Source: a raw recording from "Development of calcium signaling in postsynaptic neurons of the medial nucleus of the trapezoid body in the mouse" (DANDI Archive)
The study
The medial nucleus of the trapezoid body (MNTB) is a relay of glycinergic neurons in the auditory brainstem, each driven by a giant glutamatergic synapse, the calyx of Held. The authors imaged calcium in slices from mice aged one day to three weeks, spanning hearing onset at about day 12, while giving transmitter receptor agonists or trains of electrical stimuli.

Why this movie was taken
It is one of many such recordings, made to compare receptor-driven calcium signals across ages. This slice is from a female mouse at postnatal day 8; DHPG, an agonist of group I metabotropic glutamate receptors, was applied at an unrecorded time and dose. Left: widefield GCaMP fluorescence (brighter when calcium rises), not corrected for bleaching. Right: change from the first 40 s, roughly corrected for bleaching; dark grey is none, black -8.7%, white +26.1%. Motion is uncorrected: paired light and dark edges suggest movement, slowly darkening cells may be bleaching, and bands or uniform shifts may be optical. Every second raw frame is shown, about 6 s apart, over 0 to 595.2 s; pixels are binned 4x4. Scale is not recorded; the view may be rotated or mirrored.

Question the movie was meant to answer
Does calcium in MNTB neurons at this age change when DHPG is applied, and if so in which cells, when and for how long?

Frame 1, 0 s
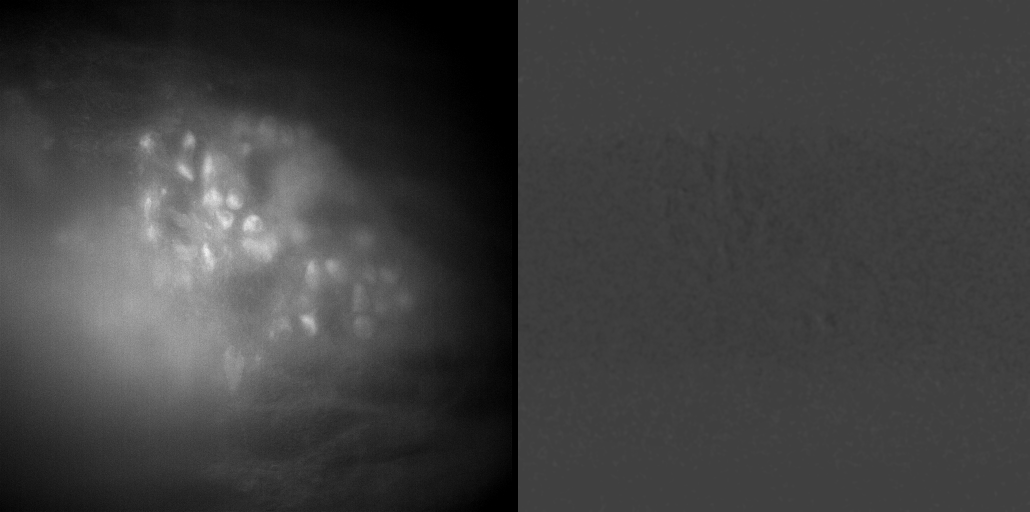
The slice holds a cluster of MNTB principal neurons, seen as a few dozen compact GCaMP-bright cell bodies in two loose groups, over diffuse glow that is probably out-of-focus expressing cells and neuropil. In the intact brainstem, a calyx of Held wraps each soma and releases glutamate. AMPA and NMDA receptors turn that release into fast depolarisation, and the neuron relays the spike as glycinergic inhibition to other auditory nuclei. At P8, before hearing onset, this drive normally comes from spontaneous cochlear activity, which slicing removes.

DHPG bypasses the fast receptors and targets mGluR1 and mGluR5. In other neurons these couple through Gq and phospholipase C to IP3, which releases calcium from the endoplasmic reticulum, and they can also open cation channels or recruit store-operated entry. The test is whether these young neurons still have that machinery and how long it keeps calcium raised.

For now the neurons appear to be at rest: no soma stands out in the change map, though this frame belongs to its own baseline. The differences in brightness between cells could reflect indicator expression, focal depth or resting calcium, so the brightest somata need not be the most active.

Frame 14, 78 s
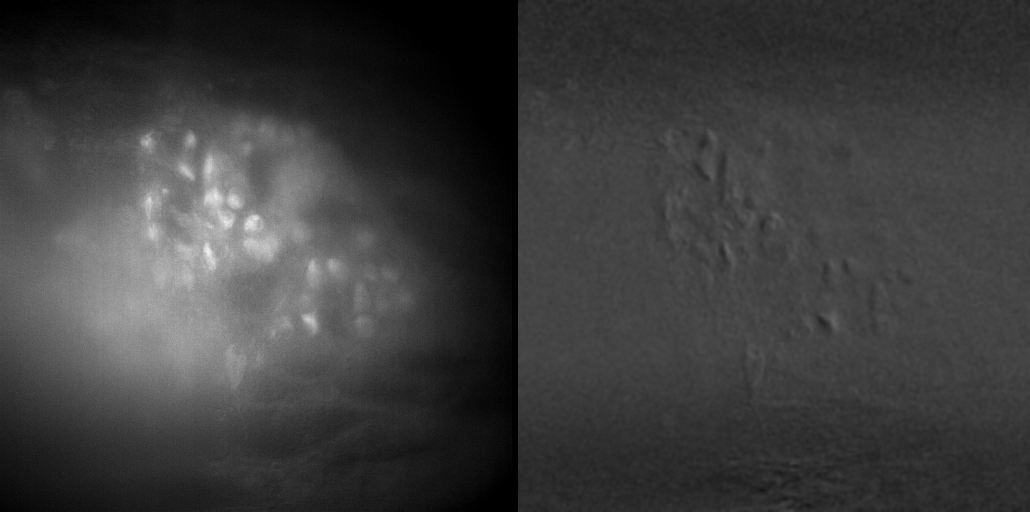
The MNTB neurons show no convincing calcium rise through 78 s, so group I receptors have either not yet met DHPG or not yet produced a signal large enough to see. IP3-driven release should brighten whole somata. Instead, from about 54 s the cells carry paired light and dark edges facing the same way, and the unlabelled-looking fibrous tissue beyond the nucleus gains similar texture. That shared pattern means the slice has shifted slightly, and the shift has persisted and grown a little by 78 s. A change in bath flow, perhaps a solution switch, could nudge the tissue this way, but so could slow settling or focal drift, so it cannot be used to time the drug.

The cells also show no obvious spontaneous calcium transients, which fits a slice cut off from cochlear drive, though sampling every 6 s would miss brief ones.

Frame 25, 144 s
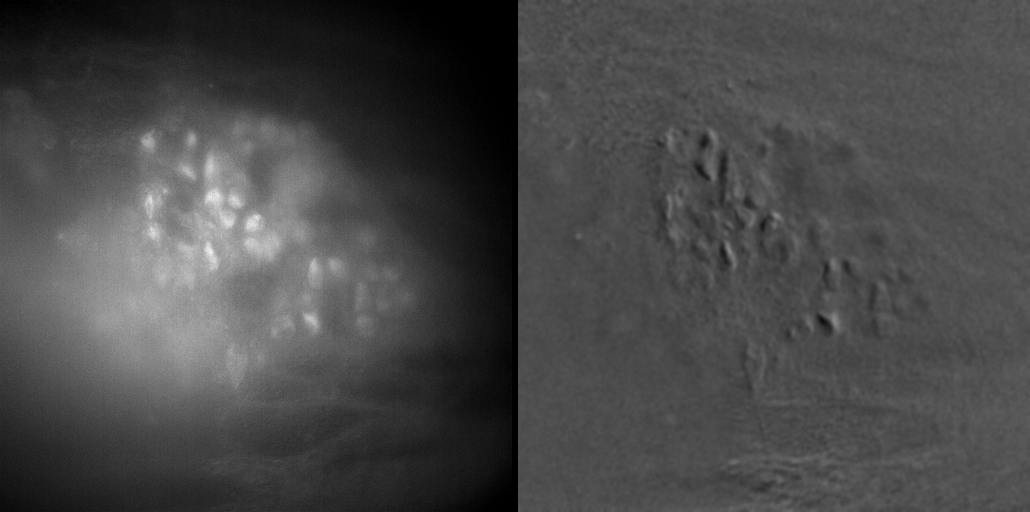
The MNTB neurons still give no convincing calcium response by 144 s, neither a shared rise across the nucleus nor whole-soma brightening in single cells. The paired edges on the somata keep the same orientation and deepen, most clearly by 132 s, and the fibrous tissue outside the nucleus sharpens with them, so the slice is still creeping. That steady growth favours slow drift or settling over one nudge from a solution switch. A small rise in sharply edged cells could be hidden, but a strong IP3-driven release should still show.

A few blurred, probably deeper somata look slightly darker throughout, more likely from bleaching or defocus than from a fall in calcium. The broad dimming at the field's margins lifts by about 102 s, including over tissue with no visible cells, so it is probably optical.

Without the application time, this silence cannot separate neurons not yet exposed to DHPG from neurons that respond weakly or not at all.

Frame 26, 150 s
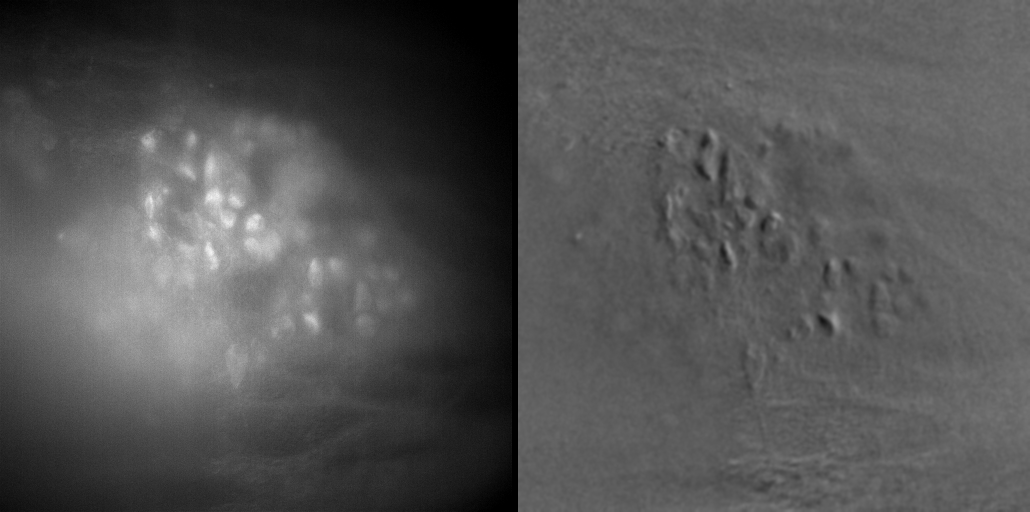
The MNTB neurons still show no calcium response of their own at 150 s. The change map lightens over about 6 s, but the lift is broad and strongest over the dim tissue outside the nucleus, where no expressing somata are visible. The cell bodies keep the same paired edges, and none fills in as a whole soma, as receptor-driven store release should make it do.

A rise in fine neuropil or glia could also look diffuse, since astrocytes in many young brain regions carry mGluR5. However, that should follow the expressing tissue rather than favour the dim margins. A small amount of added stray light, or a change in bath level or illumination, fits better because it makes the largest fractional change where baseline fluorescence is lowest. Such a change could accompany a solution switch, but it cannot date DHPG's arrival.

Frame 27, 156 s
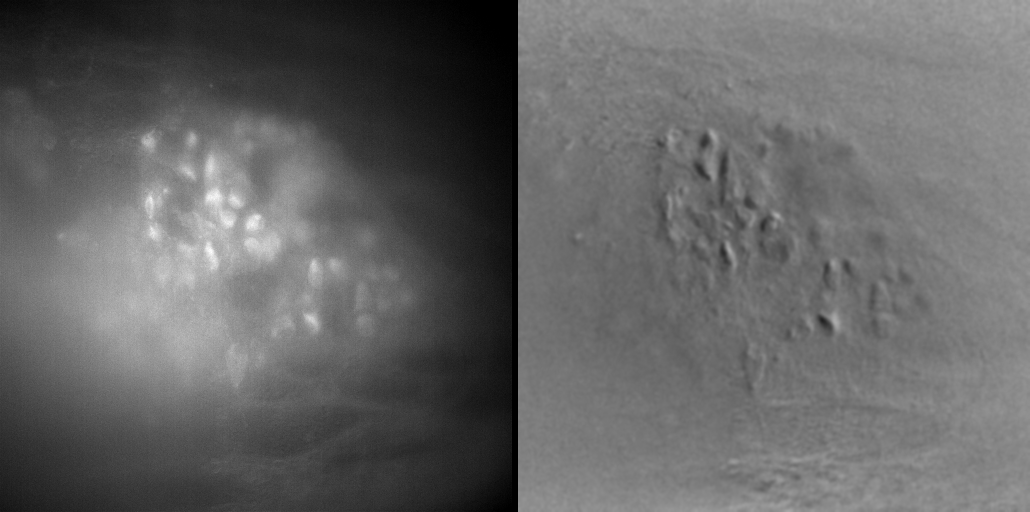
The MNTB neurons still show no calcium rise of their own at 156 s. The lightening that began at about 150 s has strengthened across the whole slice, to about 6% over the nucleus and 10% over the dim tissue beyond it. Somata keep the same paired edges, with none newly filling in.

This gradient supports the stray-light reading. Extra light added evenly is a large fraction of a faint baseline and a small fraction of a bright one, whereas calcium binding to GCaMP should scale with the indicator present and favour expressing cells. The added light is nearly the same in bright and dim tissue, which fits an even glow over the slice. The blurred somata were already darker than their surroundings before the lift, so being lifted less can only add to an earlier cause such as defocus or bleaching; they need not be losing calcium.

A weak DHPG response spread through neuropil or glia could lie beneath this offset and cannot be excluded. A strong, soma-wide store release, of the kind group I receptors drive in other neurons, should still stand out, and it does not.

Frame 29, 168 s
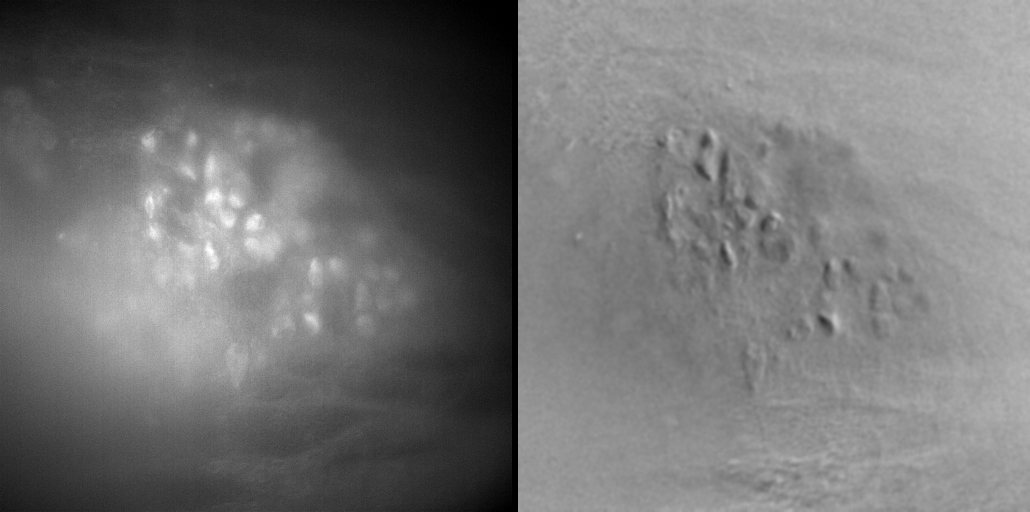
The MNTB neurons still show no calcium response of their own at 168 s. The whole slice keeps lightening, but more slowly than at 156 s, reaching about 9% over the nucleus and 14% over the dim tissue beside it. In absolute terms bright and dim tissue gain almost equally, so the expressing cells contribute little extra. The somata keep the same paired edges, and the blurred, probably deeper cells still look darker than their surroundings, with none crossing over to become brighter.

The extra darkening at 162 s and lightening at 168 s in two strips at opposite margins of the field is a separate flicker: the strips switch together, as they did before the lift began, and ignore the edge of the nucleus. It says nothing about cells, glia or the cause of the slower lift.

That slower lift rises smoothly and decelerates, as a solution mixing into the bath would, so faintly fluorescent drug solution is one possible source. A weak, slow rise shared by all the cells could be hidden in it. What is missing is the cell-to-cell contrast that strong store release in some neurons should produce.

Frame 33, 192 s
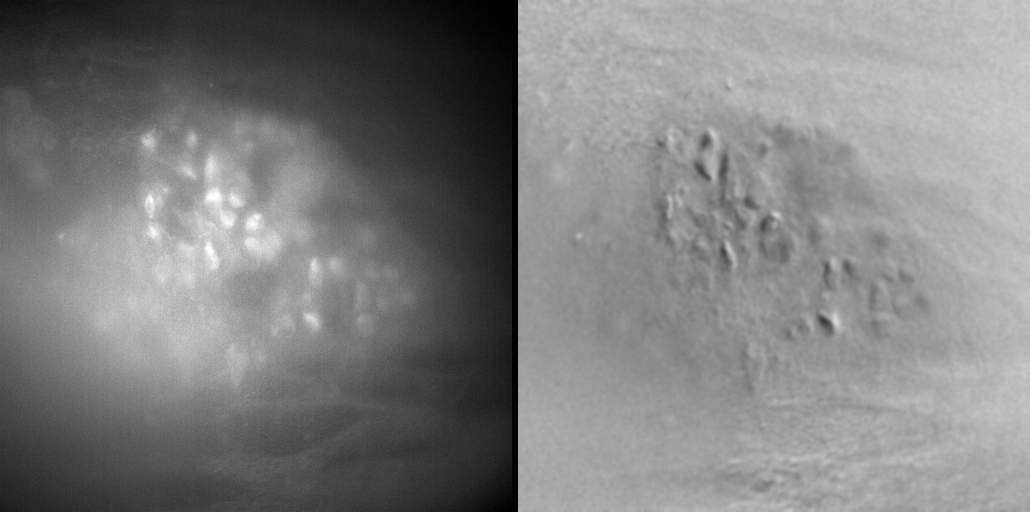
The MNTB neurons still show no calcium response of their own through 192 s. Each sharply edged soma keeps the same light and dark sides, the blurred cells stay darker than their surroundings, and none fills in as IP3-driven store release should make it do.

The lift is levelling into a plateau. Over the nucleus and the tissue beside it, it creeps from about 9% to 11% and from 14% to 17% between 168 and 192 s, with no real reversal. The sharp dip at 186 s is confined to the two flickering strips at the margins and does not interrupt the rise elsewhere.

A fast start followed by a plateau is what a bath reaching a new, steady composition would give, so this time course is compatible with DHPG solution arriving at about 150 s. Its spatial pattern is not that of a cellular response: bright and dim tissue gain about the same amount of light, whereas GCaMP should add most where cells express it. The lift therefore probably marks something in the light path, perhaps the solution itself, while a weak response shared by all the cells remains possible.

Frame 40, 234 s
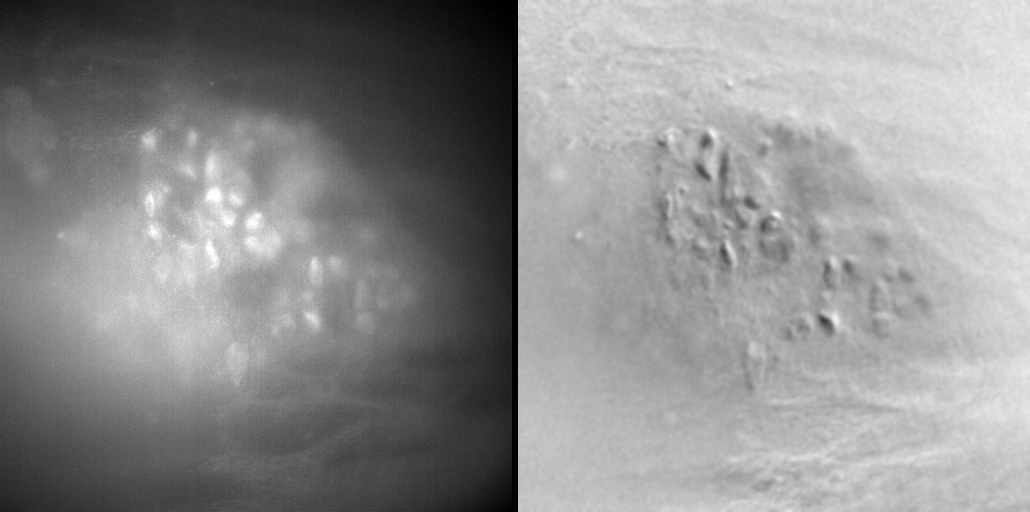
The MNTB neurons still show no shared calcium response by 234 s, but a few isolated structures deserve watching. The pale soma just below the main cluster lightens slightly across its body from about 216 s, and a faint, blurred patch well to the side of the cluster stands out more than at 192 s. A weak group I receptor response in a few cells, or in glia, could look like this.

Movement is the stronger explanation. Over the same interval the nucleus shifts in a new direction, at right angles to its earlier creep, while the well-focused somata lose contrast. The patch has been gaining contrast gradually since before the lift began, and a small bright speck nearby brightens too, as deeper structures coming into focus would. A drug response should instead start at a definite time.

The lift over the nucleus climbs slowly from about 11% to 14%, with most somata keeping their paired edges. The larger jump at 234 s is confined to the two flickering strips at the margins. The even lift remains compatible with drug solution in the bath, but it does not show that any cell has responded.

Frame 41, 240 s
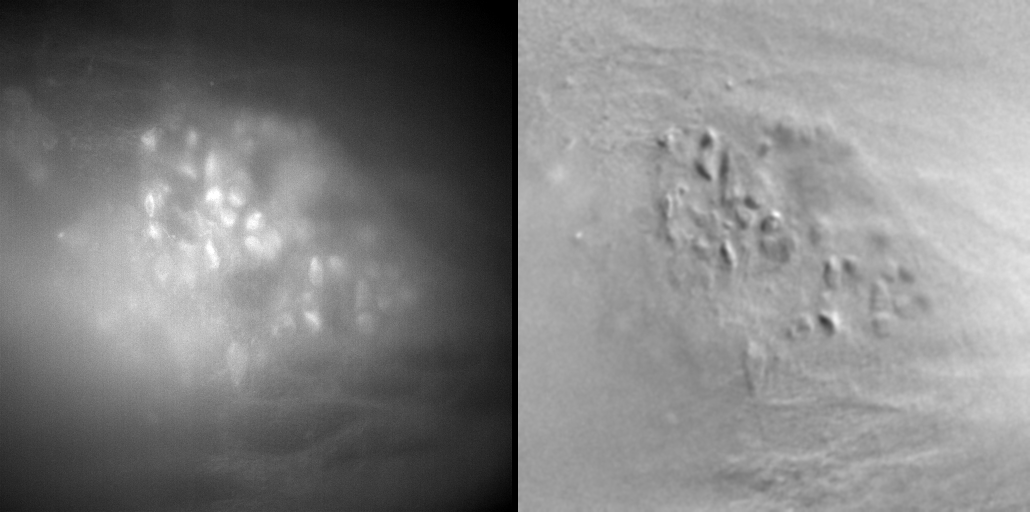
The MNTB neurons still show no shared calcium response at 240 s. The nucleus and the tissue beside it stay within about 1% of their level 6 s earlier, so the slow lift persists. The abrupt drop seen above and below the nucleus belongs to the two marginal strips that flicker together. It is neither calcium being cleared from neurons or glia nor loss of the even light over the slice.

The two candidates from 234 s hold their contrast. The pale soma below the main cluster stays slightly lighter than its surroundings, and the blurred patch to the side is as distinct from nearby tissue as before. Dark margins beside the pale soma suggest that movement or refocusing contributes, so a small calcium rise there remains only possible. Neither shows the strong, soma-wide rise expected of robust IP3-driven release.

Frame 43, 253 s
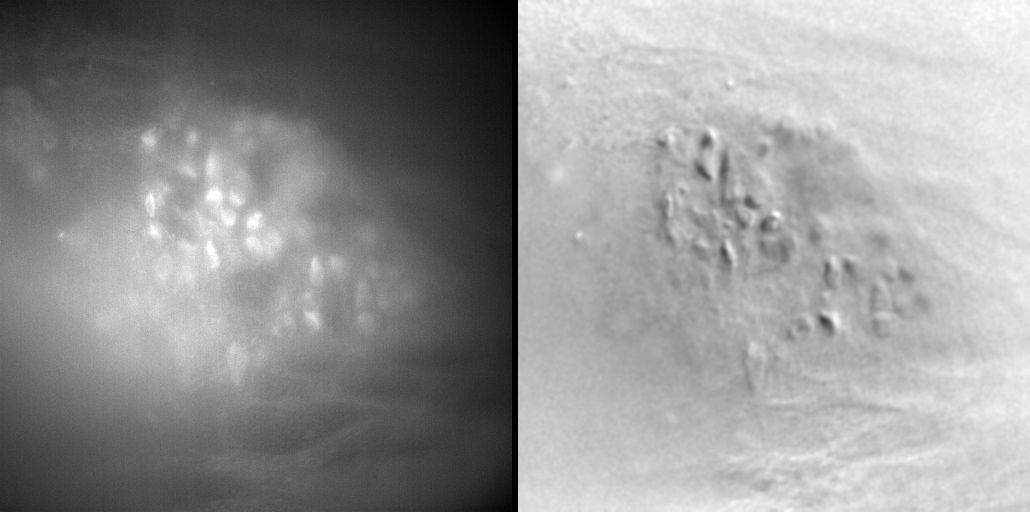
The MNTB neurons still show no calcium response of their own at 253 s. The nucleus rises only from about 13% to 15% above baseline between 240 and 253 s, continuing the slow climb of the plateau; the much larger jump above and below it is the marginal flicker switching back. The somata keep the same light and dark sides, and the blurred cells stay darker than their surroundings. If DHPG had triggered strong store release in some neurons, those cells should have gained on the tissue around them, and none clearly does.

The pale soma below the main cluster and the faint patch to its side both keep gaining a little contrast, at about the pace they had before. Gradual gain without a step fits slow refocusing of a drifting slice at least as well as a weak, sustained calcium rise.

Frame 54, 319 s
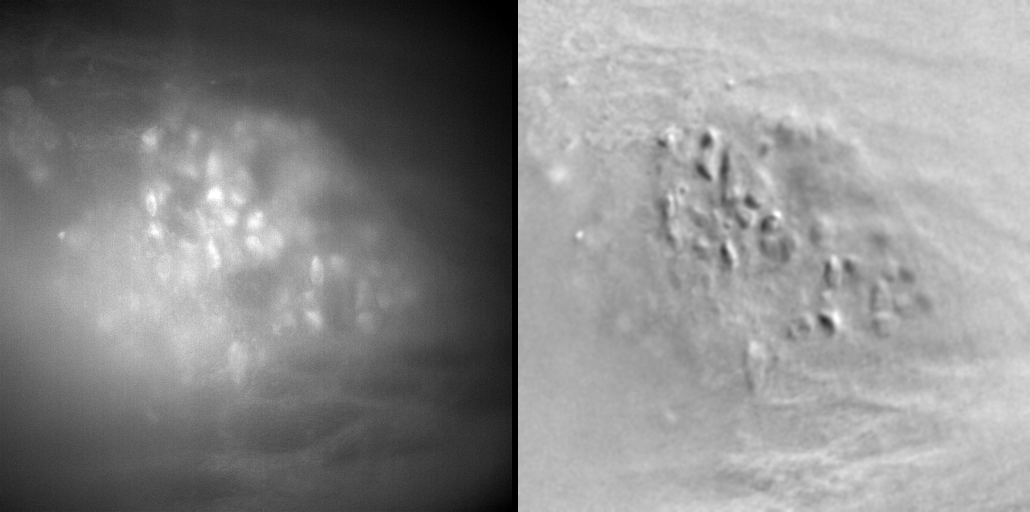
The MNTB neurons in the main cluster still show no shared calcium response by 319 s, but the even light over the slice has begun to go. Over the nucleus it peaks at about 16% near 306 s, holds to 313 s and falls to 13% by 319 s, with a drop almost as large over bright tissue as over dim. The earlier dips above and below the nucleus were only the marginal flicker. The lift has therefore lasted about 165 s, with a rapid start and now a rapid fall, as a period of drug perfusion might. If the solution was its source, DHPG has been present throughout without obvious somatic calcium release. The somata keep the same light and dark sides, which deepen as the slice creeps.

The outlying patch and the pale soma below the cluster both gain contrast, and neighbouring rounded bodies become easier to see in the fluorescence. A slow calcium rise in a few outlying neurons or glia is possible, but ring-like outlines in the nearby fibrous tissue sharpen too, so this corner is probably drifting into focus. Robust, widespread store release remains absent.

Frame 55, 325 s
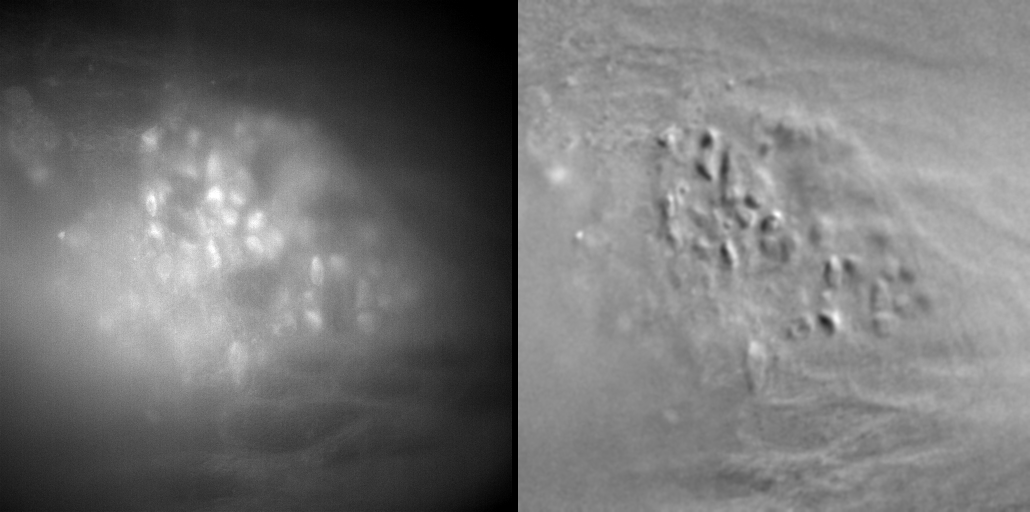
The MNTB neurons show no new calcium response between 319 and 325 s. The even light keeps falling, from about 13% to 11% over the nucleus and from about 19% to 15% over the dim tissue beside it; the steeper darkening above and below is the marginal flicker added on top. Calcium extrusion or reuptake after a DHPG response should instead dim the responding cells most, yet the somata keep the same light and dark sides. The fall is better explained by loss of the added light, perhaps as the drug solution begins to leave the bath.

The pale soma below the main cluster and the outlying patch keep their contrast while the light around them falls, along with a few faint, rounded spots in the diffuse glow. They are therefore not products of the offset. Had DHPG been sustaining calcium in them, they might be expected to begin fading as it washed out, although the response could outlast the drug; deeper cells settling into focus remain the simpler reading.

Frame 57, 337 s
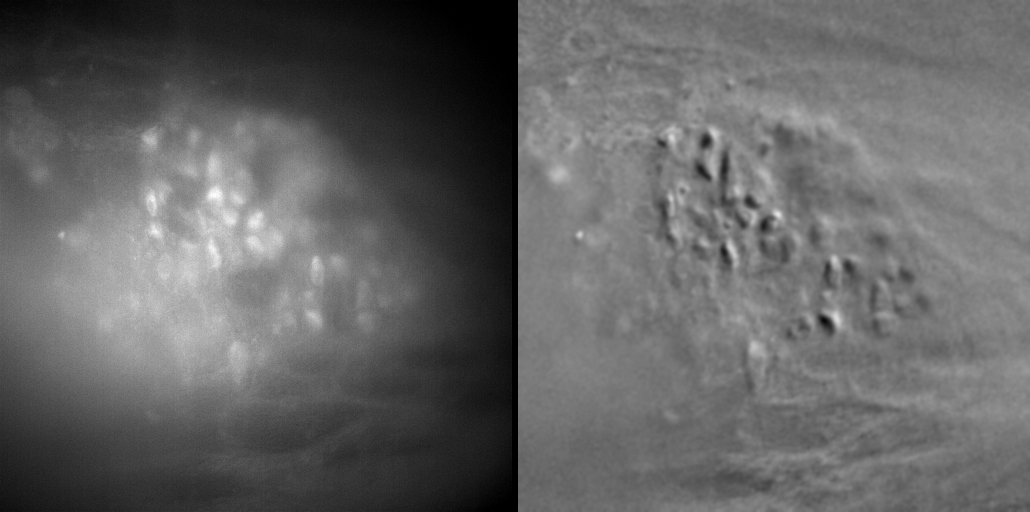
The MNTB neurons still show no calcium response of their own at 337 s. The even light goes on draining, to about 8% over the nucleus, roughly half its peak within some 25 s of starting to fall, and the decline is slowing. A fading DHPG response should be largest in the cells that had responded, but the bright expressing tissue loses no more light than the dim tissue, so this is again more likely optical, with washout of the solution a plausible cause. The further drop in the faint tissue above and below at 337 s is the marginal flicker.

With the dim tissue beside the nucleus now closer to the level of the nucleus, the comparison is cleaner, and the nucleus does not rise above its surroundings. The blurred somata stay darker than their neighbours, so bleaching or defocus probably contributes. A real fall in their calcium would be hard to distinguish from either.

The pale soma below the cluster and the outlying patch still gain slightly on nearby tissue while the added light falls, which favours refocusing over a response tied to the drug.

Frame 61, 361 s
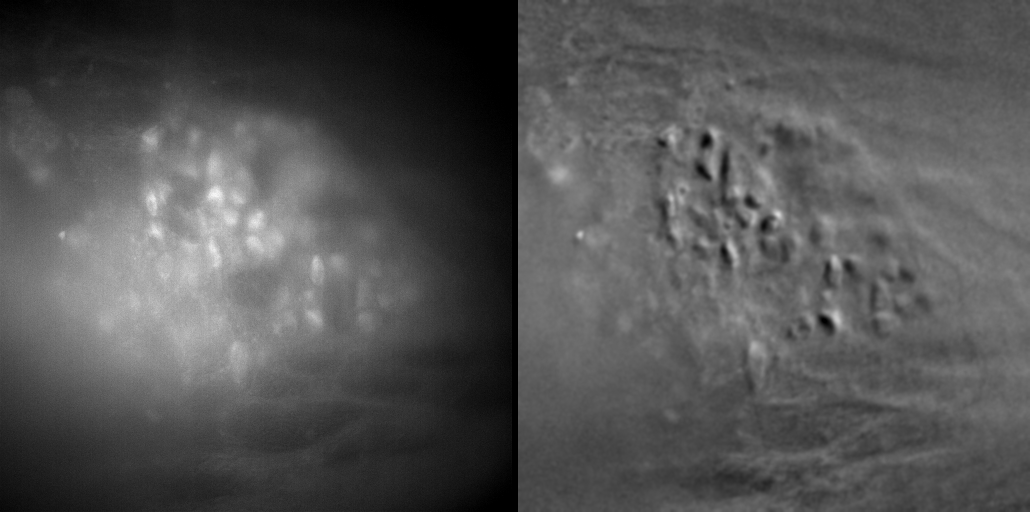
The MNTB neurons still show no calcium response of their own at 361 s. The even light declines in a slow tail, from about 8% to 5% over the nucleus, while the sharp dips and recoveries above and below it are the marginal flicker. Throughout, the somata keep the same light and dark sides, and the blurred cells gain nothing on their neighbours. Calcium clearance after a group I receptor response should be centred on the responding cells, so loss of added light remains the better explanation.

The fibrous tissue below the nucleus looks lower than the expressing region at 361 s, but it lies in a flickering strip, so this unmasks no shared calcium rise. The tissue to the side, clear of the flicker, still sits slightly above the nucleus.

The pale soma below the cluster and the outlying patch hold nearly constant contrast although more than half of the added light has gone. If that light marked the drug solution, their brightness is following focus more than drug exposure.

